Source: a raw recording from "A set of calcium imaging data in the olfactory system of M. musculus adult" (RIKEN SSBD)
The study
Two-photon calcium imaging in living adult mice, from sensory neurons to mitral/tufted cells of the olfactory bulb, comparing activity during nasal airflow and during odors at several dilutions.

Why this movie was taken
It is one trial of a concentration series (valeraldehyde, benzaldehyde and blanks) in a tracheotomized mouse under artificial sniffing, one cycle per 0.6 s (inferred). The odor is benzaldehyde 1:100, inferred from the file label. GCaMP3 (brighter when calcium rises) is in mitral/tufted cells; the structures are inferred to be their dendrites in glomeruli. Both panels show the same 509 x 24 µm strip, 0.66 µm per pixel. Top: gray fluorescence, fixed contrast. Bottom: dF/F against the mean of 48-53 s, blurred by 4 µm: black no change, red +30%, yellow +80%, white +150% or more, blue -25%, cyan -50%. Frames are 0.106 s apart, each the mean of 3 scans, covering 48.0 to 69.8 s of a 73 s recording. Stimulus times are not recorded; onset near 55 s is inferred from other trials of the series, and offset is unknown. There is no breathing trace and no motion or bleaching correction; detector offset is not subtracted, so percentages are approximate. The trial was not chosen for its content and may be uneventful.

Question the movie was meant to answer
Does calcium signal along the strip change during the odor trial, and if so where, when and in which direction?

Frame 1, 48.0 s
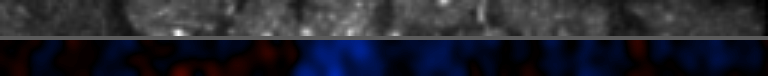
The strip crosses a row of what are probably olfactory bulb glomeruli, where mitral and tufted cells spread their apical dendritic tufts. About six or seven patches of GCaMP3-bearing neuropil, roughly 35-90 µm wide, are separated by dark gaps that probably hold unlabelled juxtaglomerular cells or vessels. In mice generally, each glomerulus collects axons from sensory neurons expressing one receptor type. These axons release glutamate onto the tufts, calcium enters through receptors and voltage-gated channels, and local interneurons restrain both the terminals and the tufts. Many sensory neurons also respond to airflow itself, so artificial sniffing can drive rhythmic input without odor. Benzaldehyde should therefore test whether particular glomeruli rise above, or are suppressed below, this airflow-driven activity.

The odor has probably not arrived yet, and the tufts are in their ongoing state. Most patches lie close to their 48-53 s mean, but one mid-strip glomerulus, the brightest at rest, sits about 10% below its own. Because the dip fills nearly that whole patch and stops near its border, it probably reflects shared activity within one glomerulus, such as a trough in sniff-locked or spontaneous input. A single frame cannot exclude slight tissue movement, and this low says nothing yet about odor inhibition.

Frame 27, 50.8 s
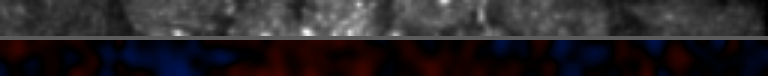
Before the inferred odor onset, the mid-strip glomerulus is pulsing rather than staying low. Its tufts rise from the 48.0 s dip to about 15% above the mean by 48.3 s, then swing roughly 10% either side of it, with lows near 49.2, 49.8 and 50.3 s and highs between them. This supports the earlier reading of the dip as a passing trough.

The lows recur about every 0.6 s, the inferred sniff period, so bursts of airflow-driven sensory input, each followed by calcium clearance, are the likely cause. Without a breathing trace, that link is not proven.

The neighbouring glomerulus on one side pulses almost as strongly, by 6-9%, but peaks about 0.1 s later in each cycle. Such a steady lag could reflect different receptor inputs or local inhibition. The neighbour on the other side instead drifts up by about 10% near 49.7 s and back, with no clear rhythm. Borders and bright processes hold their places to within about 1 µm, which argues against sideways drift, though slight focal movement remains possible. The other patches vary by only a few percent, and none shows a sustained change.

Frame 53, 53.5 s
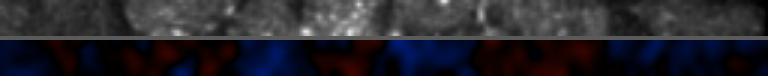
The tufts are still driven in small pulses before the inferred odor onset, and the rhythm now looks regular. The brightest mid-strip glomerulus drops about 10% below its mean near 51.5, 52.1 and 52.8 s, across its full width, with peaks of 4-7% above it between. Its neighbour on one side swings to about 9% above its mean at 52.5 and 53.1 s and falls 4-6% below it after each, trailing by roughly 0.1 s. The glomerulus on the other side dips slightly, by about 6%, at 52.5 s, with no clear cycle.

Troughs every 0.6 s over eight or nine cycles make artificial sniffing the likely pacemaker, while receptor-specific input or local inhibition sets each glomerulus's timing and depth. Adjacent glomeruli that change in opposite directions within a cycle argue against a uniform focal shift. Swings of 10-15% are thus ordinary in the most rhythmic tufts, and only about 5% in several others, so an odor response must be larger or longer lasting.

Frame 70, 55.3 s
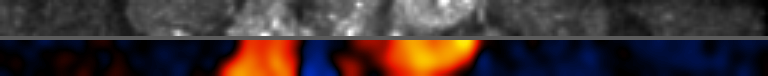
Two glomeruli have switched from background fluctuation to strong activation, very probably the start of the benzaldehyde response. They flank the brightest mid-strip glomerulus. Both stay within about 10% of their means through 55.1 s. The one that pulsed before the odor leads, at about 17% by 55.2 s; at 55.3 s both are high, averaging about 55% in the leader and 45% in the other, well beyond the earlier 10-15% swings. The rise fills each tuft up to its glomerular border while outlines hold still, so tissue movement is unlikely.

Sensory neurons whose receptors bind benzaldehyde are probably releasing glutamate onto these tufts, and the resulting depolarization lets calcium in. A rise within about 0.2 s would fit the first odor-laden airflow cycle, with onset near the inferred 55 s.

The brightest glomerulus between them is partly about 10% low, with a weak rise on the side facing the leader that could be blur or scattered light. Its dip began as an ordinary sniff trough at 55.1 s, so lateral inhibition is not shown. Whether the response lasts is still open.

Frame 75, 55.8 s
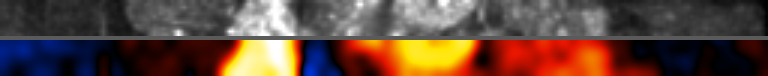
The benzaldehyde response is strengthening and recruiting another glomerulus, so odor-driven excitation outlasts the first burst. The responder that started slightly later overtakes its partner, climbing over about 0.4 s to roughly 110-150% above its mean. The partner reaches nearly 90% by 55.6-55.7 s and is already easing to about 75% at 55.8 s. Continued glutamate release probably sustains both, with slow GCaMP3 decay helping to smooth them.

The glomerulus beyond the partner stays near its mean until 55.7 s, then jumps to about 30-40% across nearly its whole tuft, far beyond its baseline swings. Its lag of roughly 0.5 s is close to one airflow cycle, so its receptor may need more accumulated odor, or its tufts may escape local inhibition only on the next cycle; both are guesses. On the strongest responder's other side, an outer glomerulus gives a first small rise of 11-13% at 55.6-55.7 s and falls again.

Within the glomerulus between the first two, the part nearest the strongest responder stays about 10-15% low and misses the airflow peak expected near 55.4 s. Brief surround inhibition is possible, though part of this strip is a dim gap where percentages are unreliable.

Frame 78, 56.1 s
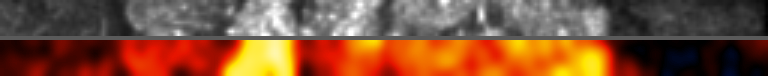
The benzaldehyde response is spreading to more glomeruli while one of the first responders already weakens, so the tufts do not follow a common time course. The strongest responder stays near 100% or above with a slight decline, but its early partner falls from about 75% to 50%. Over the same 0.3 s, the late glomerulus beyond that partner climbs to about 60-70%, confirming that its jump was not a one-frame swing.

The glomerulus between the first two now rises to roughly 20-50%, and the low strip beside the strongest responder joins in. This peak comes at about the expected sniff phase, so any surround inhibition there was brief. On the strongest responder's other side, the outer tufts dip close to their mean at 55.9 s, then reach about 20-35% by 56.1 s, many times their 5% baseline swings.

Staggered receptor activation, together with glomerulus-specific inhibition or sniff phase, could explain the different timing. The central rise need not be benzaldehyde alone, because the same glomerulus also rises modestly in a blank trial from this strip. Opposite trends and an almost unchanged glomerulus beyond the late one argue against a uniform focal shift.

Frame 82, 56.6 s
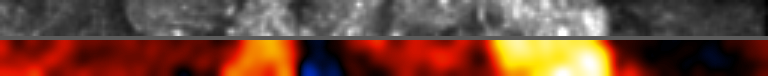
The benzaldehyde response is changing hands: the late glomerulus becomes the most active while the first responders decline. The late tufts peak near 70% at 56.0 s, sag to about 45% at 56.3 s, then surge to roughly 100% by 56.6 s. The surges lie 0.5-0.6 s apart, about one airflow cycle, so a fresh odor-laden cycle probably brings another burst of glutamate on top of calcium not yet cleared.

The strongest early responder falls steadily from about 100% to 50%, and its partner to about 20-25%, with no new burst in either. Receptor neuron adaptation, presynaptic inhibition or calcium clearance after a single strong drive could explain this.

The outer glomerulus peaks at nearly 40% at 56.3 s and fades. The glomerulus between the first two returns toward its mean, with its edge beside the early responder slightly low, as at an ordinary sniff trough, so local inhibition is not shown. Beyond the outer glomerulus, the dim end patch rises to about 20% by 56.6 s, against baseline swings of about 5%, so it too is being recruited. Stable outlines and opposite trends argue against movement.

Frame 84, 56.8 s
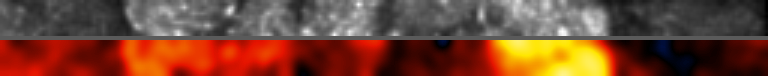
The benzaldehyde response is shifting again: the glomerulus on the outer side of the strongest early responder fires its next burst, while both first responders keep declining. Its tufts rise from about 13% at 56.6 s to 20% at 56.7 s and 40% at 56.8 s, filling the patch up to its outer border. They last peaked at about the same height at 56.3 s, roughly 0.6 s earlier, so odor-driven input on successive airflow cycles is the likely cause.

The strongest early responder falls to about 30%, and its partner to around 10%, as calcium clears. The late glomerulus eases to roughly 80% but remains the most active. The dim end patch peaks at about 20% at 56.7 s, between the late and the outer bursts.

The low edge of the glomerulus between the first responders returns to slightly above its mean, repeating its recovery around 56.1 s. This again fits a sniff-phase trough, whether from local inhibition or an input pause. Different glomeruli thus probably peak at different airflow phases, though two cycles are few to judge by.

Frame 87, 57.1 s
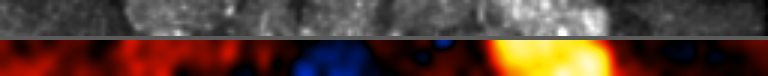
The late glomerulus is fired again while the glomeruli on the far side of the strip clear their calcium, so benzaldehyde input still arrives in separate bursts. Its tufts ease to roughly 65-95% at 56.9-57.0 s, then jump to about 110-140% in one frame. With the surges at 55.8 and 56.6 s, this makes three spaced about 0.5-0.7 s apart, strengthening the link to the 0.6 s airflow cycle. Each new surge probably adds to calcium that has not fully cleared.

The outer glomerulus holds near 45-55% until 56.9 s, then falls to 15-25%; the strongest early responder sinks close to its mean. The glomerulus between the first responders falls from slightly high to 15-20% low across most of its tuft, again as the late one surges. Local inhibition timed by the sniff could do this, but so could a pause in input, and the depth matches its pre-odor troughs. Opposite changes within steady borders argue against movement.

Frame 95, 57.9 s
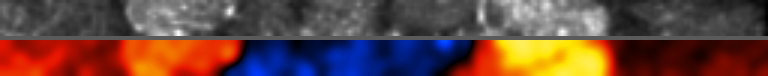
Benzaldehyde has now split the glomeruli into two groups: some are still driven in sniff-paced bursts, while the first responders have fallen below baseline. The late glomerulus peaks at 57.2 s (about 105%), eases to about 55% by 57.5 s and surges again to about 95% at 57.8 s. The outer glomerulus jumps to about 50% at 57.4 s, decays, and returns to above 40% at 57.9 s, lagging it by about 0.2 s. Both now repeat near 0.6 s over about four cycles, which strengthens the airflow link and the idea of glomerulus-specific phases. The dim end patch bursts too, to about 25-30% at 57.3 and 57.8 s, roughly five times its baseline swings.

Both first responders and the glomerulus between them end about 10-20% low, after falling below their means by 57.3 s. Single troughs this deep occurred before the odor only in the central glomerulus, and briefly, so a shared low of about 0.5 s favours real suppression. Interneuron inhibition, or receptor adaptation after the early burst, could cause it. A narrow, process-containing border of the late glomerulus rises with the outer one, so its dendrites may belong to another unit; it showed no such rhythm before the odor.

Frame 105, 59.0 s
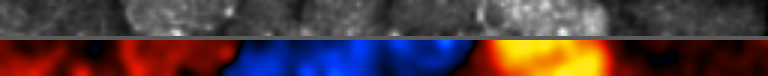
Benzaldehyde still drives two glomeruli strongly once per airflow cycle, while the three between them stay suppressed. The late glomerulus falls to about 45% by 58.2 s, surges to about 80% at 58.5 s, falls again, and returns to about 70% at 59.0 s. The outer glomerulus peaks near 50% at 58.7 s as the late one fades, then drops to 15-20% as it surges, so their sniff phases stay offset. The late peaks have stepped down on each cycle since 57.2 s, as receptor adaptation or growing inhibition would produce.

The middle trio stays 10-20% low throughout, now for over 1 s. Its sniff rhythm has shrunk too: the central glomerulus pulses only weakly and its neighbours hardly at all, although one of them pulsed clearly before the odor. Sustained suppression is therefore strengthened. Interneuron inhibition or a loss of airflow-driven input could each explain it; bleaching should not spare their neighbours.

The dim end patch still pulses once per cycle, but its peaks are falling, to about 20% at 58.5 s. Because the textured tufts of the trio stay flat at the sniff rate, sniff-locked focal movement is unlikely to make these pulses.

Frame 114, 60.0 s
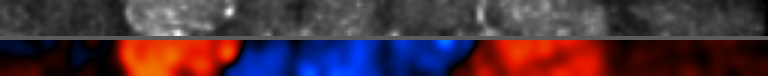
Benzaldehyde-driven activity has settled into a repeating pattern: two glomeruli alternate within each airflow cycle while the three between them stay suppressed. The late glomerulus fades from its 59.0 s surge to about 30% by 59.4 s, then returns to about 65% at 59.6 s. The outer one jumps from about 15-20% to nearly 50% by 59.2 s, decays to its low as the late one surges, and is back at about 45% at 59.9 s.

Neither falls to its mean, probably because each burst of glutamate arrives before calcium and slow GCaMP3 have recovered. The late surge is only slightly below its predecessor, but it continues a decline from about 105% at 57.2 s, and the outer peaks have slipped from just over 50% to about 45%. Gradual receptor adaptation or growing inhibition would fit this rundown.

The middle trio remains 10-20% low, now for about 2 s, and only its central member pulses, weakly; inhibition and lost airflow drive remain indistinguishable. The dim end patch peaks just after the late glomerulus, at about 12-14%, with its response shrinking by the cycle.

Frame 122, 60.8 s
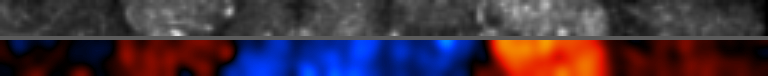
Benzaldehyde still drives the two active glomeruli alternately on each airflow cycle, but their calcium continues to run down. The late glomerulus peaks at about 45-50% at 60.3 s, fades to about 20% by 60.6 s and rises again to about 40% at 60.8 s. The outer one is at 25% during the first surge, jumps to 40-45% at 60.4-60.5 s, then drops to about 11%, its lowest in several cycles.

Slow receptor adaptation or growing inhibition could lower both. The dim end patch has faded as well, from pulses of nearly 30% early in the response to only a few percent. The glomerulus beyond the late one changes the other way: it rises to about 12-14% at 60.3-60.4 s, small but several times its pre-odor swings.

The middle trio stays 10-20% low, now for nearly 3 s, consistent with lasting suppression. Two of its members show almost no sniff-rate change while their neighbours swing by 20-30%, so sniff-locked focal movement probably contributes little to the alternation.

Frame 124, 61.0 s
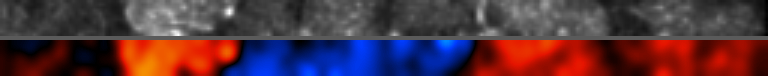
The alternation continues: the outer glomerulus fires its next burst as the late one clears calcium. The outer tufts climb from about 11% above their mean at 60.8 s to 23% at 60.9 s and nearly 40% by 61.0 s, across nearly the whole patch. This comes roughly 0.6 s after their last high, so the deep low at 60.8 s was a passing trough, although the peak is again a little smaller. Over the same 0.2 s the late glomerulus falls from about 40% to 25%, a decay that fits calcium clearance and slow GCaMP3 after its burst.

The glomerulus beyond the late one rises to about 22% at 60.9 s, between the two phases, several times its pre-odor swings and above its rise one cycle earlier. It was unresponsive at odor onset, so slow recruitment by accumulating odor, or easing inhibition as the late glomerulus weakens, could be drawing it in.

The middle trio stays 10-20% low, now for more than 3 s, with no matching pulse, so its suppression outlasts these bursts.

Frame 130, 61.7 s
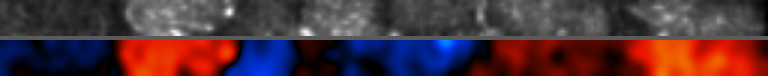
The two-glomerulus alternation breaks down as a third glomerulus becomes strongly active and one member of the suppressed trio recovers. The glomerulus beyond the late one climbs from about 15% at 61.1 s to over 50% at 61.3-61.4 s, far above baseline swings, and stays near 40%. The outer glomerulus rises again with it, to about 60%, only 0.3 s after its last burst, so its place in the sniff cycle has changed. The late one surges to just 40% at 61.2 s, then sinks to about 12%, its lowest since activation.

Between 61.2 and 61.4 s the central trio member goes from about 20% low to near its mean and stays there, while its two neighbours remain low. The trio's suppression is therefore not one shared state.

So many glomeruli changing at once points to odor ending near 61.2 s, with falling drive, release from inhibition and off-responses all possible. The same strip changes abruptly near this time in the weaker benzaldehyde trials too, and a small central rise in the blank ends soon after, though no valve signal confirms it. Steady borders and opposite trends argue against movement as the main cause.

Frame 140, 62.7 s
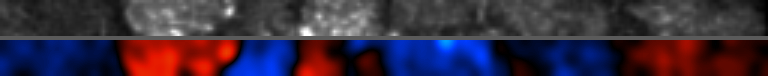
The odor drive to the late glomerulus seems to have ended: its tufts slide from about 10-20% above their mean to slightly below by 62.2 s, and end about 10% low with no new surge. Loss of glutamate input or active inhibition would both fit, and odor offset is probable but unproven.

The outer glomerulus still bursts once per cycle, peaking near 65-80% at 61.9 s, falling to about 25-35% at 62.2 s and returning to 50-70% at 62.5 s. That interval of about 0.6 s suggests airflow is still regular, so an altered cycle is now less likely. The glomerulus beyond the late one peaks with it at 61.9 s, but then fades to about 10-20%. This could be a short off-response, whereas lingering odor or rebound may sustain the outer one.

The central trio member now swings weakly, about 10-25% high on one side at 62.0-62.2 s and 62.7 s and lower between, perhaps regaining airflow input. Its neighbours stay 10-25% low, so their suppression outlasts the late response.

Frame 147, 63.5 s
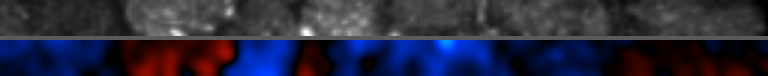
The odor-driven excitation now seems to be running down in the last strongly active glomerulus, while the airflow rhythm carries on. The outer tufts fall to about 15-20% above their mean at 62.8 s, then burst once more to roughly 35-45% at 63.0 s. They decay to about 5-15% by 63.5 s. The 0.5-0.6 s interval since the last burst fits regular airflow, but the peak is smaller and the trough deeper, so glutamate input per cycle is probably shrinking as residual odor clears. The glomerulus beyond the late one also fades from about 20% to near its mean.

The central trio member dips slightly below its mean at 63.0 s, as the outer one peaks, then returns to about 20-25% on one side at 63.2 s. That third rise about 0.5-0.6 s apart supports regained airflow input, although its location beside a bright process leaves focal movement possible. Its two neighbours remain 15-25% low and the late glomerulus about 10% low, so their suppression has not lifted as excitation wanes.

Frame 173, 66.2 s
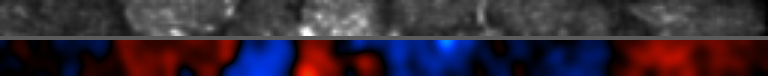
The odor-driven excitation dies away in small sniff-paced bursts, while two first responders remain low and silent. The outer glomerulus still fires once per cycle, but its peaks shrink from about 25% at 63.7 s to 19% at 64.3 s, 17% at 64.9 s, 15% at 65.5 s and 12% at 66.1 s, with troughs falling to near its mean by 64.6 s. Residual odor washing out, or slowly fading excitability, would give such a staircase. The dim end patch and part of the late glomerulus drift back toward their means.

The central trio member swings by about 7% every 0.6 s, nearly its pre-odor rhythm, so its airflow input seems restored; one side stays raised on top of this, at 20% or more at the peaks. The glomerulus beyond the late one begins to pulse as well, to about 16% at 65.6 s and 13% at 66.2 s, several times its pre-odor swings, so rebound excitability is possible.

The two first responders stay about 15% low, now for about 8 s, and neither shows a sniff rhythm, although one pulsed clearly before the odor. Slowly fading inhibition or receptor neurons left adapted by their strong early drive could outlast the odor. The blank trial shows no such loss, so bleaching is an unlikely cause.

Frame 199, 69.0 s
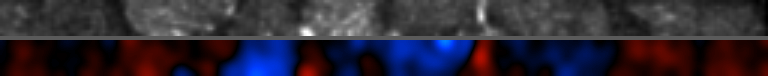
Most tufts are back to small airflow-paced pulses, while the two first responders stay suppressed. The central trio member and the glomerulus beyond the late one rise and fall together every 0.6 s: lows at 66.5, 67.2, 67.7, 68.3 and 69.0 s alternate with highs averaging 13-22% in the first and 13-18% in the second. Their shared timing suggests the same sniff phase. The central swings match their pre-odor size, but those of the glomerulus beyond are nearly three times larger, around a mean raised by about 10%, so an after-effect such as rebound excitability is likely there. The outer glomerulus also pulses, by about 6%, leading them by 0.15 s, which argues against a uniform focal shift.

The two first responders remain about 15% low, now for about 11 s, with no visible share in this rhythm. Persistent inhibition or adapted input could hold them down. The process beside the late glomerulus brightens slowly, but it does so after weaker benzaldehyde as well and not in the blank, so it more likely reports calcium than focal drift. The late glomerulus stays about 5% low.

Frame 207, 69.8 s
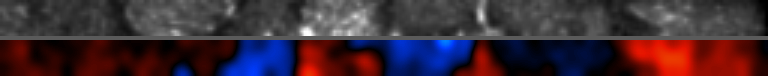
The tufts continue their airflow-paced activity, with glomeruli peaking at different phases as they did before the odor. The glomerulus beyond the late one climbs from about 6% above its mean to 20% at 69.2-69.3 s, falls to 10% at 69.5 s, then reaches about 23% by 69.8 s, locally over 35%. The central trio member rises and falls with it. The outer glomerulus is about 8% high at 69.1 s, dips below its mean at 69.4 s and recovers by 69.7 s, so it leads them. Intervals near 0.6 s strengthen the airflow link.

That last peak is several times the pre-odor swings of this glomerulus, which stayed within about 3%. Rebound excitability or altered inhibition could raise it; weaker benzaldehyde leaves a similar rise here and the blank does not, so focal drift is a poor explanation.

The two first responders stay about 15% low, about 12 s on, without pulsing; inhibition and adapted input remain unresolved. Overall, calcium rose in several glomeruli from about 55.2 s, in staggered order, and strong excitation had largely subsided by about 63.5 s. The trio's later suppression shows that the response had both directions.

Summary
Mitral and tufted cells collect sensory input in glomeruli, where glutamate release raises tuft calcium and interneurons can restrain it. Before about 55 s, some glomeruli pulsed by 10-15% every 0.6 s, at their own phases, very probably with artificial sniffing. From 55.2-55.3 s, two glomeruli flanking a third rose abruptly, probably as benzaldehyde arrived; the stronger reached about 110-150% by 55.8 s. A late glomerulus joined at 55.8 s, and by 56.1 s most of the strip was raised. From 57.3-57.8 s, the first responders and the glomerulus between them fell 10-20% below baseline and largely lost their rhythm. The late, outer and dim end glomeruli kept bursting every 0.6 s at different phases, with late and end peaks shrinking steadily. Around 61.2-61.7 s, probably at odor offset, the late response collapsed, the glomerulus beyond it activated, and the central trio member recovered. The outer bursts then dwindled over several seconds. Small sniff-paced swings followed, but the first responders stayed low through 69.8 s.

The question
Yes: calcium changed in both directions, differently in each glomerulus, and odor is the likely cause of the large changes. At 48.0 s tufts show baseline variation. At 56.1 s excitation spans most of the strip except the glomerulus beyond the late one. At 59.0 s the late glomerulus is strongly raised and the outer one modestly so, while the trio is low. At 61.7 s activity has shifted to the outer glomerulus and the one beyond the late one. At 69.8 s two trio members remain low. In the blank trial from this strip, only small rises appear between about 55 and 62 s, chiefly about 13% in the central glomerulus, with no strong early responses or lasting lows. Weaker benzaldehyde repeats the early burst and later suppression of the first responders. Stimulus times are unrecorded, and small focal movement cannot be fully excluded.

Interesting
1. The first responders switch from strong excitation to suppression lasting about 12 s. Feedback inhibition or receptor adaptation could end their drive. In other mice, higher odor concentration can make glutamate input strongly adapting, and suppressed tuft calcium was usually accompanied by suppressed glutamate input [PMC8059884], which favours loss of input. The switch is fairly certain, and its return in weaker benzaldehyde trials but not the blank makes bleaching or drift unlikely. Test by imaging receptor-neuron terminals alongside tufts and blocking GABA receptors locally.

2. The outer and late glomeruli alternate within a 0.6 s cycle, and the outer one's phase differs during odor from that before and after it, so sniff phase could help encode odor identity. I am fairly confident of the alternation, because suppressed tufts between them stay flat at the sniff rate, which movement would not spare. Test by recording airflow, changing its rate, and comparing odors at the full scan rate.

3. The glomerulus beyond the late one misses the early excitation, creeps up from about 60.3 s, then jumps to over 50% at 61.3-61.4 s as the late one fades, and later pulses above baseline. This could be an odor-off response or release from inhibition. The rise is clear, its cause uncertain. Test by varying odor duration with a recorded valve signal, then silencing local interneurons.

